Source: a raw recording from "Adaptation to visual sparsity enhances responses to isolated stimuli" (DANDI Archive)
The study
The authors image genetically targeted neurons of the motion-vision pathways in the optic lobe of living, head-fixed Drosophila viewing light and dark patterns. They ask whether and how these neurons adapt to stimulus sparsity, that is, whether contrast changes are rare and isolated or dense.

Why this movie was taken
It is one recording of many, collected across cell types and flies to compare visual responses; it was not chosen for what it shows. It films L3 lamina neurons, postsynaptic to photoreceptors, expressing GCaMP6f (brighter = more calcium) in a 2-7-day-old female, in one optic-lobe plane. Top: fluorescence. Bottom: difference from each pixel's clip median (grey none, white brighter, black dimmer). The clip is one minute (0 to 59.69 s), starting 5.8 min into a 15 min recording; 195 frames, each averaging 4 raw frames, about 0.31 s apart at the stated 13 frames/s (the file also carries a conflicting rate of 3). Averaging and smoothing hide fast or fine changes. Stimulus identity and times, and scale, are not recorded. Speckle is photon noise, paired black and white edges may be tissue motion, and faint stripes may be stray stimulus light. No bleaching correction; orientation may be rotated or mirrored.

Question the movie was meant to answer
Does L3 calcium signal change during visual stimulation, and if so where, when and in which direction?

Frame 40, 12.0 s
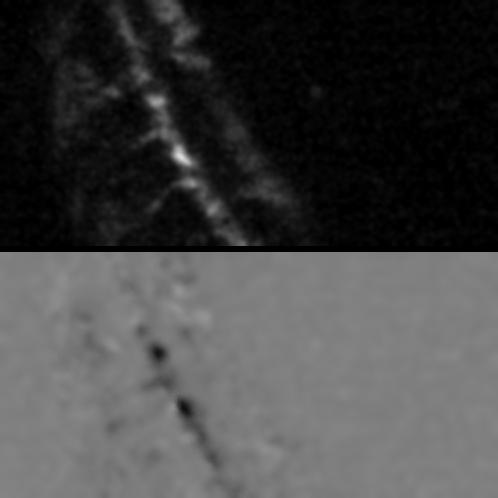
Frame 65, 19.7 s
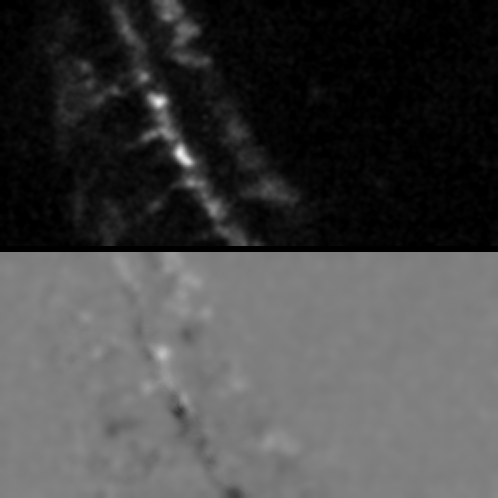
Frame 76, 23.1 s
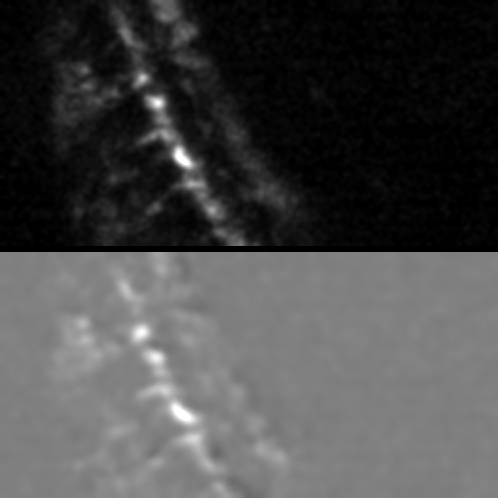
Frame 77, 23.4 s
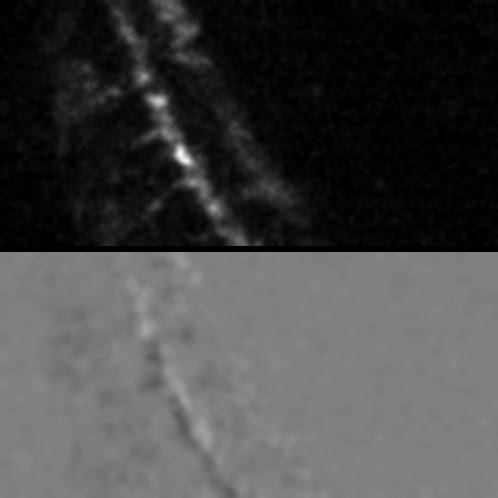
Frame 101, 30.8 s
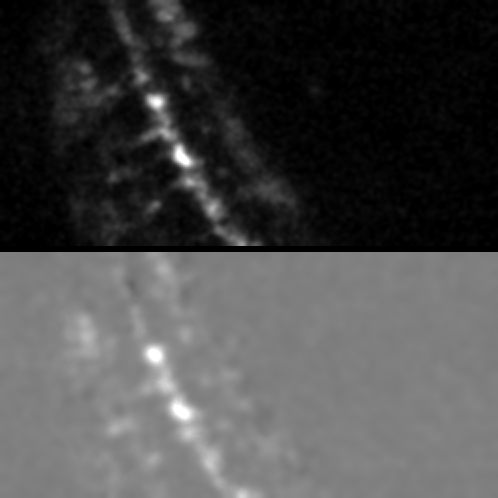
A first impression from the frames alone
L3 terminals switch together between sustained high, low and high calcium states, at the frames when possible stray light changes. Seen: the row stays above its clip median to 11.4 s, is about 20% below by 12.0 s, is mostly low to 45.8 s, then is mostly high from 46.2 to about 54 s. The possible stray-light stripes strengthen at 11.7 s and weaken at 46.2 s. Established: light hyperpolarizes L3 through histamine, and L3 has a sustained luminance component. Inference: the states follow slow luminance epochs with little full adaptation over at least 11 s high and about 34 s low. Two transitions only, and no stimulus log.

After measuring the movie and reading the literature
L3 calcium steps as the visual stimulus changes
A row of fly visual neurons stepped together from high to low calcium and back; the first step came just as stray projector light showed the display had changed, with little change in average light, so a switch between busy and mostly still patterns may be the cause, but no stimulus record was available to test that.

The cause of these calcium states cannot be tested here: there is no stimulus log, no calibrated light level and only one minute, with two transitions. In one of the two the stripes do not switch sharply.

L3 neurons carry photoreceptor signals to the medulla, hyperpolarise to light and hold a sustained signal (established; PMC8967382). The first reader saw a row of probable L3 terminals move between high, low and high calcium with stray-light stripes, and inferred slow luminance epochs.

The states are real. The registered row sits at 1.22, 0.89 and 1.18 times its median, stepping at frames 39 and 151. All 10 bins fall, then all 10 rise; the outer band stays flat. The low state is not quiet: it carries 14 brief rises, each in at least 6 of 10 bins, with no clear stripe change.

A periodic stripe pattern outside the tissue appears within about a frame as L3 falls at 11.4-11.7 s. At 46.2 s it does not change sharply (p=0.10), though its average later halves. In the two other L3 movies, 4 of 4 stripe switches go with L3 changes in the same direction, but L3 starts to rise about 1.5 s before one of them and shortly before another, and many brief rises have no stripe change. The coupling is loose.

Stripes are not a brightness meter: they vanish in darkness (other2), and also during flashes (other3) when light is above grey. Fine noise variance outside tissue falls to 0.54 and about 0.67 in those movies' dark periods, but is 0.96 and 1.02 in the main movie's two high epochs. That could still hide about 10% dimming in the first (inference), the measure varies by region from 0.92 to 1.02, and some pixels are clipped. Coarse irregular light fluctuation is 4.5 and 2.4 times greater in the high epochs.

My best reading, about 55%, is a change from contrast-rich frames to mostly steady grey with isolated events and then something intermediate. It fits the study's design (abstract), and the flash epoch of other3, where L3 is high without dimmer average light, is one further case. Luminance, global or local to these columns, remains possible (28%), and an unrelated second rise too (12%).

The source paper was not found, so whether it plots such shifts is unknown. Sustained, little-adapting L3 calcium is published (PMC8967382). What is left is a lead from one fly: a possible shift in mean L3 calcium at similar mean light.

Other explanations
1. Slow luminance epochs tracked by L3 (the first reader's reading), about 28%. For: textbook L3 behaviour, seen in other2 (grey to dark: 0.87 to 1.80 for about 3 s) and the dark periods of other3; the roughly 10% dimming cannot be excluded, nor a local luminance change in these columns' receptive fields. Against: variance changes far less than in the dark periods, and not at all in the second high epoch; stripes are not a brightness meter, being absent also during flashes in other3 with light above grey.
2. Display change at 11.7 s, but an internal or unrelated rise at 46.2 s, about 12%. For: no sharp stripe change there; calcium then drifts down at 0.022/s. Against: stripe and coarse-fluctuation averages do shift.
3. Depth or motion artefact, about 5%. For: some outer pixels are about 10% dimmer in the high state (a check map). Against: steps within a few frames, 10 of 10 bins, no sustained shift, outer band average flat.
4. Stray light in the row signal, under 1%: tissue-free variation is a few raw units against hundreds.

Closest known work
Nearest: PMC8967382 (opened). L3 axon terminals with GCaMP6f show sustained calcium to OFF steps and to 10 s full-field luminance flashes, strongest at the darkest, with 'little adaptation'. Same: cell, sensor, plateaus, sign. Differs: known luminances, no near-equal-light epochs. Left as new: only a possible shift in mean L3 calcium with stimulus density at similar mean light, untested here.
PMC11450186 (opened): L3 terminals follow 1 Hz gratings across luminances; the passages read report no dense-versus-sparse state.
PMC8371135 (opened): Tm9, downstream of L3, is sustained to OFF flashes.
Source paper (record abstract only): sparsity dependence of early visual neurons.

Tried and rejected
Global gain: rejected, outer band flat. In-plane motion: no step in shift. Stripes as trigger of every rise: rejected. Stripe power as light meter: rejected by flashes in other3; Mi1 high with stripes weak in other6 agrees. Tissue-free mean as light meter: unusable because background was subtracted per frame. Replacement noise variance: positive controls pass, but about 20% of tissue-free pixels are clipped at zero (20.6, 20.2 and 19.1% in the three epochs), and by region the first-epoch ratio runs from 0.92 to 1.02. Frame-by-frame proxy against L3: no consistent relation. Tm2 other4: stripes off at 0-4.3 s, no clear sustained change (1.10 on, 1.08 off).
PROCESSING: 4-frame averaging blurs changes faster than 0.31 s and sets the stripes' apparent speed by aliasing, so step timing is good to about a frame and the stripes' true frequency is unknown. The clip median defines 'high' and 'low' but cannot make the top-panel steps. Background subtraction removes mean light. A one-minute excerpt gives two transitions only. None of these could by itself produce a step in the row without one in the outer band.

